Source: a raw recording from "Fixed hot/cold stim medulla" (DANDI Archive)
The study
The authors image live larval zebrafish by two-photon microscopy while water flowing past is warmed and cooled, to ask how medulla neurons represent hot and cold.

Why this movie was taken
It is one of many optical planes (index 15; depth not stated), each recorded during its own run of the sequence. Fish 91, 6 days old, nac -/-, carries Elavl3-H2B:GCaMP6s: each small spot is a neuronal nucleus, brighter when its neuron is active. One grey panel, aimed at the medulla (hindbrain), may include neighbouring regions; orientation may be rotated or mirrored. 171 frames cover 0-1068 s, each a 6.3 s average of 15 raw frames, so faster events are blurred. Pixels 0.893 µm; lightly smoothed, fixed contrast, gamma 0.75; no motion or bleaching correction, and focus may drift. Approximate temperatures: 24.6 °C to 32 s; 19.4 by 79 s; 24.5 by 109 s, held to 139 s; 29.7 by 169 s; 28.4 by 196 s; 32.6 by 225 s, then near 31.9 to 308 s; 19.3 by 415 s; 18.2 by 498 s; 24.2 by 545 s; 25.2 by 629 s; 31.1 by 664 s, held to 736 s; 25.7 by 810 s; 24.2 by 870 s; 18.7 by 926 s, held to 971 s; 27.4 by 1009 s; 25.3 by 1052 s; 28.5 at the end.

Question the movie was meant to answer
Does the brightness of nuclei in this plane change with water temperature, and if so which, where and when?

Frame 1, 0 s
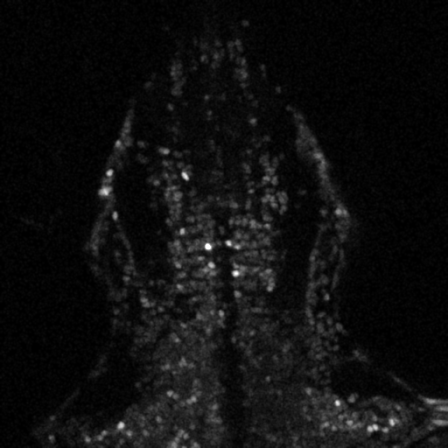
The system is the larval hindbrain, where temperature information from the skin becomes neural activity that can guide swimming. In other larval zebrafish work, trigeminal sensory neurons respond to heating and cooling and send axons into the hindbrain. Neurons there can encode absolute temperature or its rate of change, and some increase firing on warming while others do so on cooling. When a neuron fires, calcium enters the cell and reaches the nucleus, where H2B-tethered GCaMP6s brightens. Nuclear signals rise and decay over seconds, so this reporter follows slow thermal ramps better than single spikes.

The water is now near 24.6 °C, before the first cooling, so this is the reference state. Neuronal nuclei lie on both sides of a dark midline, in transverse rows in the middle of the brain and more diffusely at its broad end. The narrowing end probably leads toward the spinal cord, which would put the broad end toward the midbrain.

Most neurons are dim, while a few beside the midline and some in the broad end and lateral tissue are bright. These may be spontaneously active or simply hold more indicator. One frame cannot separate those options or show thermal tuning; repeated changes across hot and cold steps could.

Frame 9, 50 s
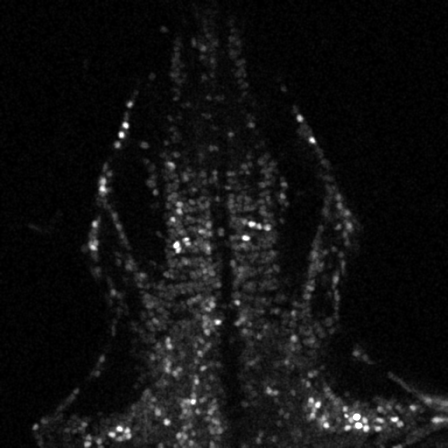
Cooling from 32 s may be starting to recruit hindbrain neurons, but most of the change since the first frame came earlier. Between 0 and about 19 s, the tissue shifted through focus: whole sets of nuclei were replaced, the transverse rows extended, and the bright midline neurons of the first frame disappeared. The 25-31 s state, still near 24.6 °C, is therefore a better reference than the first frame.

Not all the early change is focus, however. Small matching groups beside the midline, at the base of the rows, are bright by 6-25 s while the water is steady, then fade by 50 s. Spontaneous or swim-related firing could explain them; cooling cannot have started it.

Against the 25-31 s reference, many bright neurons, including a short row and a lateral group in the mid-hindbrain, were already lit before cooling, so these cells do not need cold to be active. From 31 to 50 s, as the water fell to roughly 22-23 °C, the lateral group, a neuron beside the midline, and scattered neurons in the broad end and its lateral flanks brightened further while their neighbours held position. Slow nuclear calcium build-up in cooling-sensitive neurons could explain this, but so could spontaneous activity or residual focus drift. Dimming on rewarming and brightening at later coolings would support cold tuning.

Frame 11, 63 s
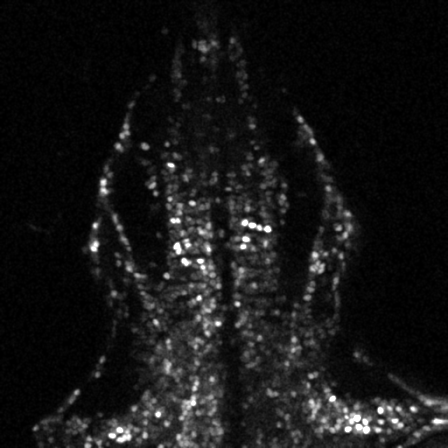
More hindbrain neurons light up as the water cools to about 21 °C, but a focus change probably contributes to the latest step. Little changes up to 57 s, although a few mid-hindbrain neurons start to brighten: one beside the already lit lateral group, and others at and near the medial end of the short row across the midline. By 63 s these neurons are bright, and further neurons have joined them on both sides, more densely on the lateral group's side. This gradual rise in particular neurons, while nuclei next to them stay dim, fits calcium accumulating in cold-driven or spontaneously active cells.

Between 57 and 63 s, however, nuclei along the outer lateral strands dim or are replaced, and the transverse rows change texture. The fish therefore probably shifted slightly in depth, perhaps by moving, so the widespread brightening cannot all be read as recruitment. The midline neuron that rose earlier has stopped brightening, which weakens its case for tracking falling temperature.

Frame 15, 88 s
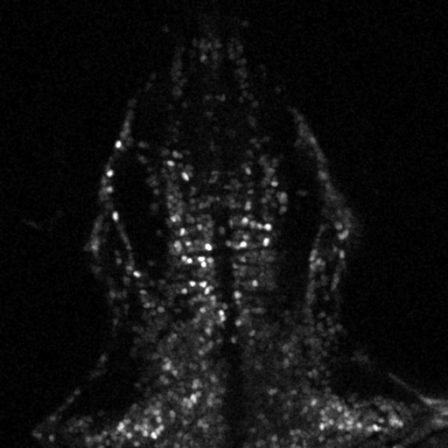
The hindbrain's apparent cold response grows until about 75 s, as the water approaches its 19.4 °C minimum, then recedes once rewarming starts at 79 s. By 69 s, neurons behind the lateral group, on the same side and close to the midline, brighten in patches, and by 75 s these patches extend through the rows. Matching neurons across the midline brighten less: at 75 s the strongly lit area of the rows is about twice as large on the lateral group's side. Slow calcium accumulation in cold-driven cells, or in premotor cells recruited by cold-evoked swimming effort, could explain this.

The fall from 82 to 88 s takes in the lateral group, the middle of the short row, the broad end and the outer strands, all of which had brightened in the cold. Its spread therefore fits withdrawal of cold drive as the water warms. Other nuclei appear and the gaps between rows sharpen, so a depth shift contributes, but frame-to-frame change in tissue structure is no greater than usual here.

Some neurons stay bright at 88 s, including medial cells in several rows; slow decay of nuclear calcium and GCaMP6s could hold them up. Repeat coolings must separate tuning from focus.

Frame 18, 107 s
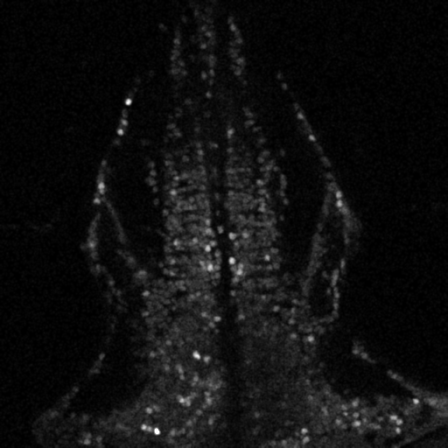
The hindbrain neurons that were bright in the cold fade as the water rewarms from about 21 to 24 °C, but the tissue also keeps moving through focus. The clearest evidence for real calcium decline comes from 88 to 94 s: many neurons in the short row and the patches across the midline still hold their positions yet dim. Neurons in the outer strands dim too; some of these had brightened in the cold, but the tissue is shifting faster than before, so focus probably contributes. Only a few of the bright cells can still be matched at 101 s.

By 107 s the rows and midline gap extend farther toward the narrow end, and mostly dim, evenly labelled nuclei fill them. This is largely a different set of cells, so their dimness cannot show that the earlier neurons switched off. Neurons flanking the midline stand out by 107 s; they may be warming-responsive, swim-related or newly in focus.

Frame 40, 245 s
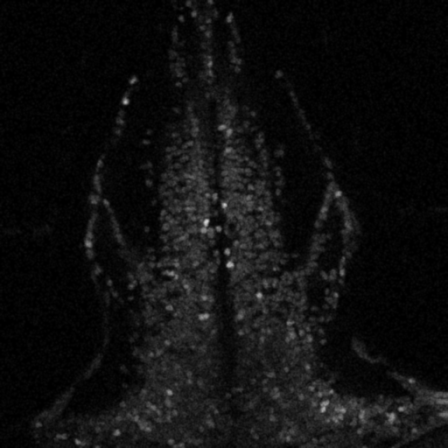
Warming does not recruit the hindbrain uniformly; neurons instead light in brief, often one-sided groups. The broadest event comes first, at 113-119 s, just after the water settles near 24.5 °C. Cells flanking the midline, a transverse band where the rows meet the broad end, and scattered row cells on both sides brighten together, then mostly fade by 132 s. Nuclei smear along the body axis at 113 s and the depth then shifts, so a swim attempt and changing focus both probably contribute; a rising temperature is not needed.

Few neurons stand out at 151 s. At 163 s, near 29 °C on the first warming ramp, row and broad-end neurons flash mainly on one side of the midline and are dim again by 169 s. At 220 s, near the end of the second rise to about 32.6 °C, row and broad-end neurons brighten mainly on the other side. Alternating sides suggest lateralized premotor drive, such as attempted turns, which free larvae make more often and more widely in warm water (PMC8456632), at least as well as a response to warming rate. Depth shifts contribute.

Most row cells dim by 245 s although the water stays hot. A small broad-end group on the last active side remains a little brighter than before the warming, so a weak, slowly fading heat response is possible.

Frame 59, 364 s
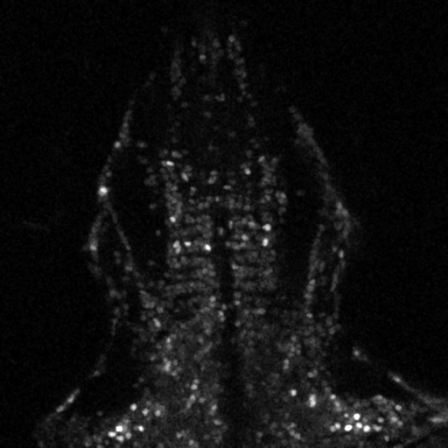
Cooling now appears to drive a strong, bilateral rise in hindbrain activity, though a depth shift inflates the last step. During the hot plateau to 302 s the tissue drifts slowly through focus. A small broad-end group, on the side that lit at 220 s, stays moderately bright to about 270 s and then weakens, which is compatible with an adapting heat response. At 276 s nuclei smear along the body axis while cells at the base of the rows brighten on both sides for a single frame, probably during a brief swim attempt. One bright midline neuron fades by 264 s and the other by 283 s, weakening the case that those two sustain a heat code.

After cooling begins at 308 s, a small cluster in a mid-hindbrain row, already faintly lit at 302 s, brightens through 327 and 346 s while nearby nuclei stay dim. Broad-end neurons, previously bright mainly on one flank, brighten on both by 364 s, as do more row neurons on both sides of the midline. The water is then still about 25 °C, so these cells, if thermal, probably respond to falling temperature rather than absolute cold; swim-related drive remains possible.

Between 346 and 364 s, however, the rows near the narrow end drop out, so some of the newly bright neurons have probably just entered focus.

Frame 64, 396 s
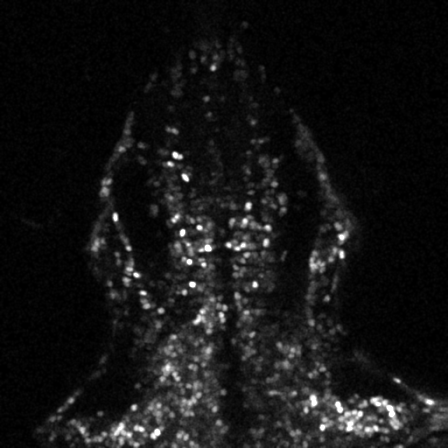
Hindbrain neurons are recruited progressively on both sides as the water cools steadily from about 25 to 21.5 °C, the clearest evidence yet for a cold response. One neuron in a mid-hindbrain row is faint at 371 s and bright by 383 s while most of its neighbours stay dim, and a neuron at the matching position across the midline follows by 390-396 s. More row neurons, lateral-strand neurons and the broad end also brighten, with a medial broad-end patch rising strongly on one side by 396 s.

The cooling rate is nearly constant, so late recruitment could reflect different cold thresholds, integration of sensory input or slow nuclear calcium build-up; cold-evoked swimming drive also remains possible. My earlier preference for falling temperature over absolute cold therefore need not apply to these later cells.

Slow drift still replaces nuclei near the narrow end and in some rows, but many brightening neurons hold position, so focus alone cannot explain the rise. It resembles the spread through the rows at the first cooling.

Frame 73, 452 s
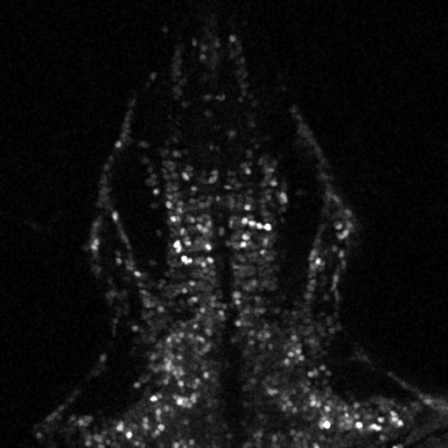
Hindbrain neurons hold their cold-associated activity to the end of the fast cooling, then many fade although the water stays near 19 °C. That favours a response that adapts or tracks falling temperature over one that steadily reports cold. What is probably the matched pair from the last interval, across the midline, stays bright to 427 s. The later-recruited member then dims by 433 s and the other by 440 s, while nearby nuclei keep their places. Many neurons of one lateral broad-end flank also fade after 415 s, with several lateral-strand cells following. Given slow decay of nuclear calcium, their firing probably fell earlier, and waning swim drive could look the same.

Not all cells follow this course: the medial broad-end patch fades by 427 s, starting while cooling continues, and some row neurons remain bright at 452 s, perhaps responding in a more sustained way.

Drift changes many nuclei between 440 and 452 s and extends the rows toward the narrow end, so the pair's final disappearance is weak evidence of silence.

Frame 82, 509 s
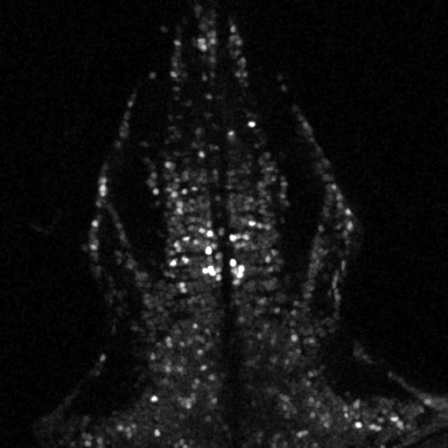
Hindbrain neurons close to the midline switch on together on both sides as rewarming starts, after activity has mostly declined during the cold hold. From 452 to 490 s, near 18-19 °C, the short chain of bright row neurons and many broad-end cells dim gradually. This supports adaptation in part of the population and weakens my suggestion that those row cells sustain a cold signal, though slow drift contributes and a few lateral row cells stay lit.

The paired medial groups are dim at 490 s, more than twice as bright in the 6 s average that begins at 496 s, and brighter still at 509 s, while the rows and midline around them barely change, so focus is an unlikely main cause. Warming begins at about 498 s and the water is still near 18 °C, so if the trigger is thermal it must be the very start of the rise rather than heat level. The averaging cannot show whether firing began just before or just after warming. Their synchrony could equally reflect premotor neurons in a swim attempt, and groups at the same place lit at 6-25 s in steady water. A few neurons toward the narrow end brighten too, so recruitment is not confined to the midline groups.

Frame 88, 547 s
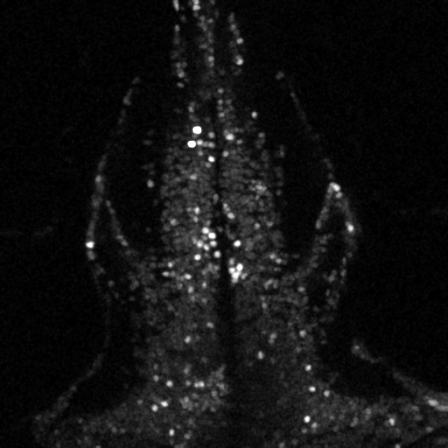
The paired midline groups stay active through most of the rewarming, then part company. They are brightest at about 509-515 s and dim only slightly by 521 s, with the rows around them still in place, so their activity outlasts the onset of warming by at least 20 s. Sustained drive, or slow calcium decay after a strong burst, could explain that. The neurons of one broad-end flank fade over the same period, as expected if cold-associated firing is ending.

From 528 s the tissue moves through focus: the rows and midline gap extend toward the narrow end, much as in the first rewarming, so thermal expansion probably contributes. One midline cluster survives this shift and is almost undimmed at 547 s near 24 °C, when warming has ended, which does not fit a signal of warming rate alone. Its partner across the midline is largely replaced by other bright cells, so that asymmetry need not be neural.

Two neurons on one side, toward the narrow end, brighten from 528 to 540 s and stay bright. Nearby cells change much less, which suggests calcium build-up from warming or swim-related drive, but entry into focus could contribute.

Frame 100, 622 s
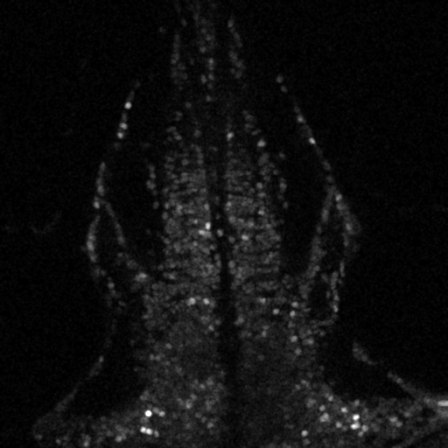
Several hindbrain neurons stay active, or at least bright, for about 50 s after rewarming ends. With the water now held near 24-25 °C, neither warming rate nor slow reporter decay explains this well. Sustained firing near this temperature, spontaneous activity, or simply more indicator in these cells could.

The two neurons toward the narrow end remain the brightest of their neighbours to 572 s. One then fades by 609 s while the other stays lit, so they probably do not share a single drive. This weakens my suggestion that warming alone lit them. The medial cluster that survived the earlier shift thins to a chain along the midline by 584 s, while the group across from it persists to 609 s, dimmer.

The tissue drifts slowly from 572 s, then faster after 597 s. Nuclei smear along the body axis at 609 s, and at 615 s row and flank neurons on both sides brighten for a single frame, probably a brief swim attempt at steady temperature, with shifting focus contributing. By 622 s the pair and most of both groups have gone, and different neurons are bright on both broad-end flanks. Neither of these last changes can be read as switching off or recruitment, because the plane has changed.

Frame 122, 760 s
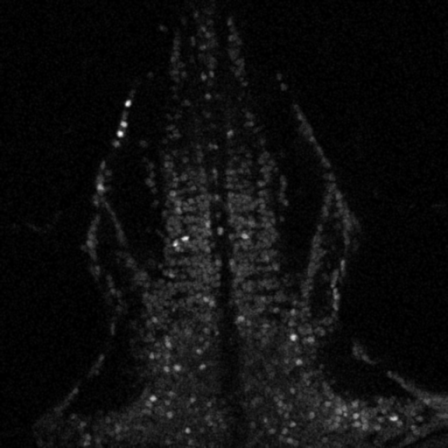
Warming produces no uniform heat response, but small groups of hindbrain neurons become active at different times during the hot hold. The flank cells of the broad end dim by 647 s, as the water passes roughly 28 °C, which could reflect suppression by warming. At 666 and 691 s a depth shift fills the rows toward the narrow end, so the cells then bright beside the midline may only have entered focus.

By 716-722 s the tissue is back near the plane it held at about 641-647 s, allowing a fairer comparison of 31 °C with 27-28 °C. A cluster beside the midline is now much brighter, and cells across from it are brighter too. This cluster fades by 735 s while the water stays hot, which argues against sustained heat coding; a swim-related burst could explain it. A broad-end group on the short row's side, dim at 641 s, is also brighter from about 703 to 735 s. The same part of the brain brightened in the earlier hot hold, so a weak, one-sided heat response is possible there.

A flank neuron bright at 735 s partly persists at 760 s. Two adjacent row neurons and several outer-strand cells on the same side brighten between those times. Cooling from 736 s could drive them, but one ramp cannot exclude spontaneous activity.

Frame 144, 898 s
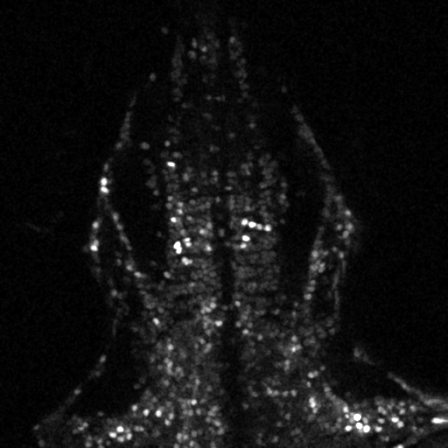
Hindbrain neurons begin another cold-associated response, and its timing favours cold range over cooling rate alone. From 736 to 810 s, cooling toward 26 °C recruits mainly scattered row cells and one broad-end flank. That flank dims by 829-854 s as cooling slows, though focus shifts at 804-829 s contribute. These shifts bring a useful control: at 804-823 s, near 25-26 °C, the tissue lies close to the depth it had at 390-427 s, yet the rows, broad end and lateral strands that were then 1.4 to 2.3 times brighter are mostly quiet. Focus therefore cannot explain the earlier cold-associated rise.

Faster cooling from 870 s brings a clear rise by 898 s, near 21-22 °C, although it is still smaller than the peaks of the first two coolings. The short row and the group across the midline, only partly lit at 854 s in nearly the same places, become very bright, while both broad-end flanks and lateral strands also light up. This resembles the earlier coolings, so cold input is a likely driver, although swimming effort could add to it.

Small paired groups beside the midline brighten from about 860 s, before the fast cooling, peak at 873 s and dim by 885-898 s, suggesting a brief premotor or spontaneous burst rather than cold coding. The outer-strand cells noted at 760 s fade by 785 s during continued cooling, weakening my suggestion that cooling drove them.

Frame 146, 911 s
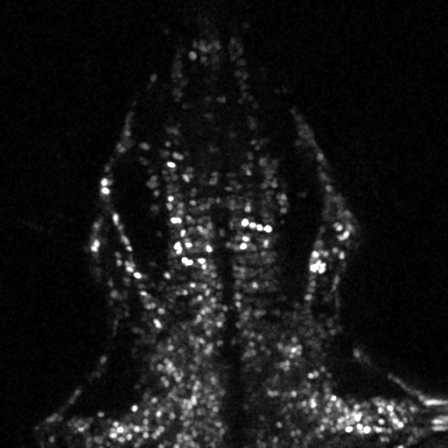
The cold-associated response is still spreading, as the water falls from about 21.5 to 20 °C. Neurons already bright in the short row stay lit, and its dimmer middle members catch up. Across the midline, more medial cells of the bright group switch on by 905 s, followed by a patchy rise through the rows behind it and into the broad end. The short row's side rises much less there, repeating the one-sided spread seen at a similar temperature in the first cooling. Such repetition favours cold input reaching a consistent set of neurons late in the ramp, through higher thresholds or slow calcium build-up, although cold-evoked swimming drive could do the same.

A compact lateral-strand cluster on the short row's side brightens strongly and holds its position, so activity is likely there. One broad-end flank also rises, but nuclei near the midline on that side change or dim slightly, so a small tilt or depth shift probably adds to the asymmetry.

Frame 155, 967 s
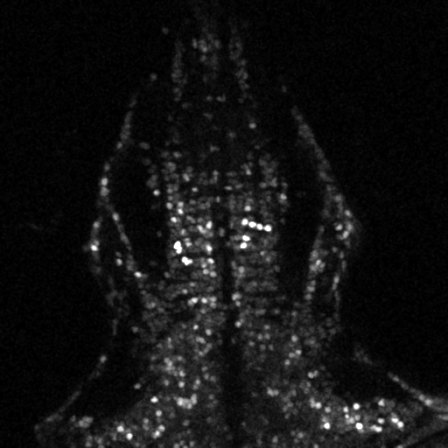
Hindbrain neurons separate into faster- and slower-fading groups once cooling stops and the water is held near 18.7 °C from about 926 s. The lateral-strand cluster stays bright to 917 s, then declines steadily and is dim by 967 s, while the strand nuclei beside it keep their places. Many broad-end cells and several of the recently recruited medial cells also fade. Adaptation, or loss of drive tied to falling temperature, could explain this; waning swim effort could too.

The short row and a few neurons across the midline remain bright, more than slow reporter decay alone would readily explain. Similar row cells outlasted their neighbours in the earlier cold hold but later dimmed, so slow adaptation fits better than permanent cold coding.

A medial row segment behind the bright group stands out from about 942 s. Late recruitment is possible, but slow drift, which alters the outer strands and the broad end's edge, could also have exposed it and exaggerated some fading.

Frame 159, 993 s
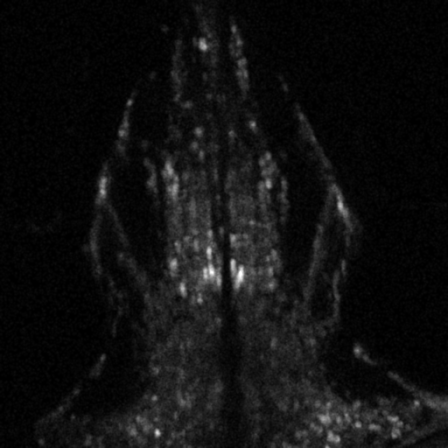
Paired neurons beside the midline switch on again as rewarming begins at about 971 s, repeating the event near 500 s, while cold-associated activity falls. The groups brighten on both sides by 974 s and further by 980 s, with nearby rows largely in place, so focus alone is an unlikely cause. A repeat at a second rewarming is compatible with drive from rising temperature. Similar groups also lit at 6-25 s in steady water, however, and from about 860 s before fast cooling began, so spontaneous or swim-related premotor activity fits at least as well. A neuron toward the narrow end brightens and fades over the same period.

The short row, the lateral group across the midline and the broad end dim by 986 s, as expected when cold drive is withdrawn. The outer strands dim too, so drift probably contributes.

At 993 s, near 24 °C, nuclei smear along the body axis, so the fish probably moved, perhaps in a swim attempt. Other losses and newly bright lateral clusters in that frame cannot be read as activity changes.

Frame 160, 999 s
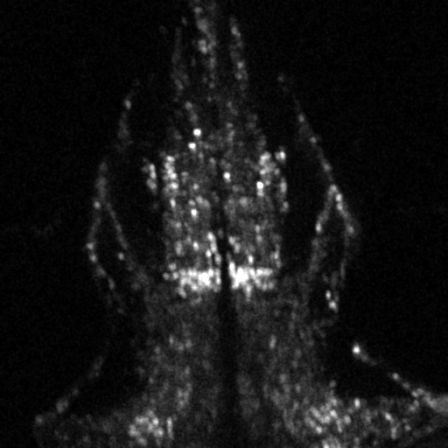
Hindbrain neurons on both sides of the midline light up together in the most abrupt event so far, as the water warms quickly through about 25 °C. A transverse band where the rows meet the broad end is already brightening near the midline in the smeared 993 s image, and by 999 s its cells are about twice as bright, well out to either side. No earlier frame shows this band more than half as bright, although the tissue has drifted through many depths. The midline gap and strands keep roughly their places too, so the cells were probably recruited within seconds rather than moved into focus, though a depth shift after the movement surely alters which cells are seen. A weaker version lit at 113 s, also while nuclei smeared.

Such synchrony with movement probably reflects swim or struggle drive, or sensory feedback from the movement, more than absolute temperature. This is also the fastest warming ramp, so warming rate could have provoked the movement.

The lateral clusters and two neurons toward the narrow end were already visible at 993 s, so their sharper, brighter appearance may partly be recovery from blur.

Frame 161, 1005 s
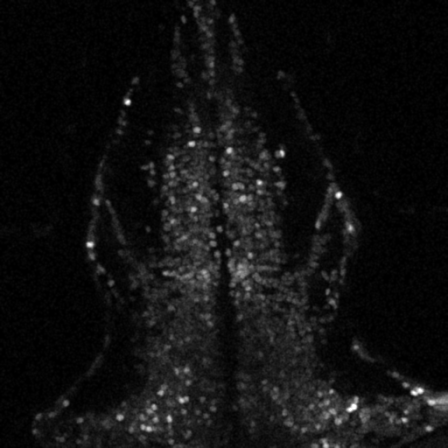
The hindbrain's bright band is largely gone within one 6 s step, while the water is still warming through about 26.5 °C, so these cells do not simply report rising temperature. About four fifths of the band's extra brightness is lost. Nuclear GCaMP6s fades over seconds, so a brief synchronous burst that has ended could account for part of this, and a faint bilateral remnant near the midline looks like its decaying tail. Round, evenly dim nuclei now fill the rows and the tissue beside the band, where few were distinct at 999 s, so the fish has also settled at another depth after its movement, and that probably explains the rest. A single struggle, with motor or feedback drive to neurons on both sides and a shift of the tissue, would produce both.

The two neurons toward the narrow end hold their places but dim, and both lateral clusters fade. Scattered broad-end and strand cells stand out, as does a neuron beside the midline, but with the plane changed, none can be called warm-activated.

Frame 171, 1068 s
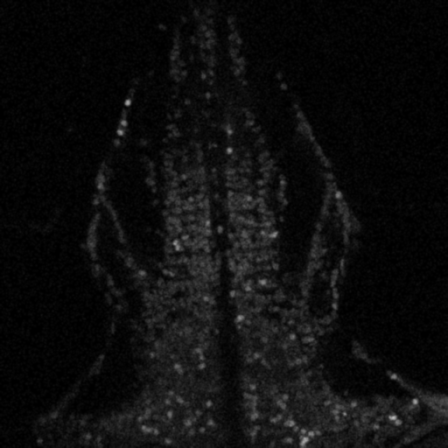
The hindbrain returns to sparse activity as the water cools slightly from 27.4 to 25.3 °C, then warms to 28.5 °C. The bilateral remnant beside the midline is gone by 1018 s, which fits decaying calcium, although many row nuclei also change and focus must contribute.

Single cells and small groups then take turns. Two neurons beside the midline toward the narrow end flare at 1024 s and weaken by 1037 s. A compact lateral cluster near the broad end stays in place, brightens to 1037 s, then fades by 1055 s. A row neuron across the midline stands out at 1049-1055 s. With such different timings, spontaneous or swim-related firing is at least as likely as response to mild cooling.

By 1068 s the rows retreat and the midline gap widens, so the final dimming is mainly drift, and the last warming produces no clear recruitment. Across the movie, recurrent cold-associated activity, in rows on both sides, the broad end and the lateral strands, remains the strongest thermal response; a broad-end group on the short row's side, brighter in both hot holds, is only a weak heat candidate.

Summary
Larval zebrafish skin warms and cools with the water. In other work, trigeminal neurons carry that signal to the hindbrain, where it can guide swimming. Here nuclear GCaMP6s reports slow calcium build-up in hindbrain neurons.

Each of the three coolings recruited neurons in the mid-hindbrain rows on both sides, the broad end and the lateral strands, with similar peaks at about 75 s, 414 s and 917 s. Recruitment spread through each ramp. Many cells then faded during the cold holds (433-490 s and 917-967 s), as expected if they adapt or follow falling temperature, while the short row lasted longer. Paired midline groups switched on at the start of two rewarmings, at 496 and 974 s.

Warming gave mostly brief, often one-sided activity, on one side at 163 s and the other at 220 s. One broad-end group on the short row's side was modestly brighter in both hot holds. Bilateral bursts with smeared nuclei, at 113, 276, 615 and most strongly 999 s, probably accompanied movements. The tissue's depth drifted with temperature throughout, so many other changes cannot be assigned to neurons.

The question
Yes for cold, and only weakly for heat. The tissue lies at nearly the same depth at 804-823 s (25-26 °C) as in the coolings, yet the rows, broad end and lateral strands are about 1.4 to 2.3 times brighter at 69-75, 390-427 and 904-929 s (18.7-22 °C), so focus cannot explain the rise. Two other planes of this fish, and a second fish, brighten at the same three times. The most selective cells, a matched row pair and a lateral-strand cluster, brighten strongly only then. The short row and the group across it are less strictly cold-tuned, because many of their cells were already lit at 24.6 °C before the first cooling.

In heat, the broad-end group on the short row's side is up to 1.5 times brighter than at matched depth near 24-29 °C, at 220-270 and 703-735 s, but fades or varies within each hold. No group holds a steady heat signal. Absolute cold and cooling rate remain unseparated. Swimming drive is less likely as the main cause of the cold rise, since larvae swim less often and less far per bout at 18 than at 26 °C (PMC8456632), but the tail was not recorded here.

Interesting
1. Paired midline groups light together at 496 and 974 s, as rewarming starts, but also at 6-25 s and from 860 to 873 s in nearly steady water. I am fairly sure of the activity; premotor or spontaneous firing now looks at least as likely as detection of thermal change. Tail recording, with paralysed fish and ramps of different rates, would separate these.

2. Late in cooling, strongly lit cells cover about twice the area in the rows opposite the short row at 75, 396 and 911 s, but the sides become equal by 427 s. This could mean lateralized thermal circuits, a turning bias or different recruitment speeds, but a tilted plane is a serious alternative. Confidence is low to moderate. Volumetric imaging of several fish, with one-sided trigeminal ablation, would test it.

3. A compact lateral-strand cluster, apparently outside the main brain mass, lights in all three coolings and fades in both cold holds, by 967 s in the last, before the short row. Lateral clusters on both sides brighten in the cold in another plane of this fish and in a second fish. It may be a cranial sensory ganglion whose input adapts. The activity is very likely, the identity a guess. Atlas registration or ganglion markers, then ablation, would test whether it drives hindbrain cells.

